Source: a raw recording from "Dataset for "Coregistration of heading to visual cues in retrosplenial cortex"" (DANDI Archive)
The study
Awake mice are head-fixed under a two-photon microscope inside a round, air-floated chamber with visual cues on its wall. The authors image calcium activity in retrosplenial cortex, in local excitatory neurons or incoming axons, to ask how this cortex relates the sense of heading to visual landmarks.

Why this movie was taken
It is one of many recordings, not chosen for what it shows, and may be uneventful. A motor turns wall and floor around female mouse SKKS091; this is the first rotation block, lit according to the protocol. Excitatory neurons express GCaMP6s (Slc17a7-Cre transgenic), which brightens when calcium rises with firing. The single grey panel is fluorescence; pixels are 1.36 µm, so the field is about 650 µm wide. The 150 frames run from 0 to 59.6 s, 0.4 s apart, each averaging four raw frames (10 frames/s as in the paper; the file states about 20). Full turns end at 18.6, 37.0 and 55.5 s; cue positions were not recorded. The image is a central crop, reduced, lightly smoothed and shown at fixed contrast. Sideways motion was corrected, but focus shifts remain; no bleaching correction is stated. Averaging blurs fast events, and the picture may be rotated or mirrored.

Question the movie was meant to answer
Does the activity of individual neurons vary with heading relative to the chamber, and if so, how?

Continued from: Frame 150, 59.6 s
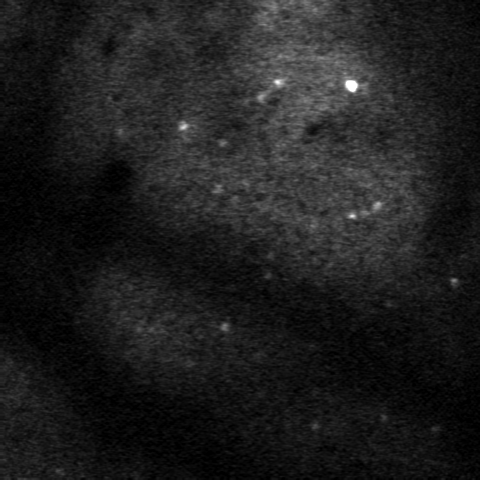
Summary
Retrosplenial excitatory neurons combine visual landmarks with heading and self-motion signals; their spikes admit calcium, which GCaMP6s reports and then outlasts by a second or more. A changing, sparse subset held high calcium. Several cells bright at 0 s faded within 2–4 s as the early recruit switched on by 6 s. The ring-shaped cell became intense at 8.4 s, dipped around 22, 34.4 and 44 s, and was intense again at the end. A mid-group burster rose at 13.6, 30.4 and 41.6 s, and its partner near 9, 27.5 and 45.5 s. A late burster peaked at 16.8 and 21.2 s, then never returned.

Focus also moved. Neuropil texture away from active cells matches between about 0 and 43 s, and among about 16.4, 21.6 and 42 s, but not between 12.4 and 59.6 s. The lower pair's handovers are probably mainly focus. Firing must explain more where focus matches: the ring-shaped cell and early recruit are absent at 0.0 s but bright at 43.2 s.

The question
The movie answers this only partly: activity changes during rotation, but heading tuning is not established. The burster's partner is the best candidate, rising about 9 s into all three turns. However, two faint cells about 300 µm away rise and fall with it, and the recurrence disappears once their shared signal is removed. A plane shift or common drive that repeats with rotation therefore remains possible.

The two lower-edge neurons also repeat, the larger peaking about 14 s into each turn, but both are bright at several other headings and partly follow focus. The burster, late burster and ring-shaped cell fail to repeat cleanly. About 8% of 119 spots repeat across turns at a level where 5% would by chance; three comparison recordings gave 10–13% and contained cells repeating more strongly. Three turns, unknown cue positions and no stationary control leave arousal and spontaneous firing open.

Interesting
1. The tissue seems to revisit one depth near 16, 22 and 42 s, which are about 16, 3 and 5 s into their turns, so rotation alone is unlikely to set depth; posture or running might. I am fairly confident of the shift, not its cause. Filming behaviour alongside a reference volume with an activity-independent vessel label, an approach used to correct axial motion elsewhere [PMC7318612], would test it.

2. The ring-shaped cell holds high calcium for over 12 s at a time. This could be persistent firing, perhaps tied to arousal, or unusual calcium handling. Prolonged calcium is fairly certain, its cause is not. Targeted electrical recording with pupil and running measurements would separate these.

3. Two lower-group neurons are bright at 0.0 s but weak at 43.2 s under similar focus. They may have fired spontaneously, or responded to rotation starting, although the chamber is already turning at full speed when the clip begins. I am confident that calcium fell, but a link to motion onset is a guess. Repeated starts and stops, in light and darkness, would test it.

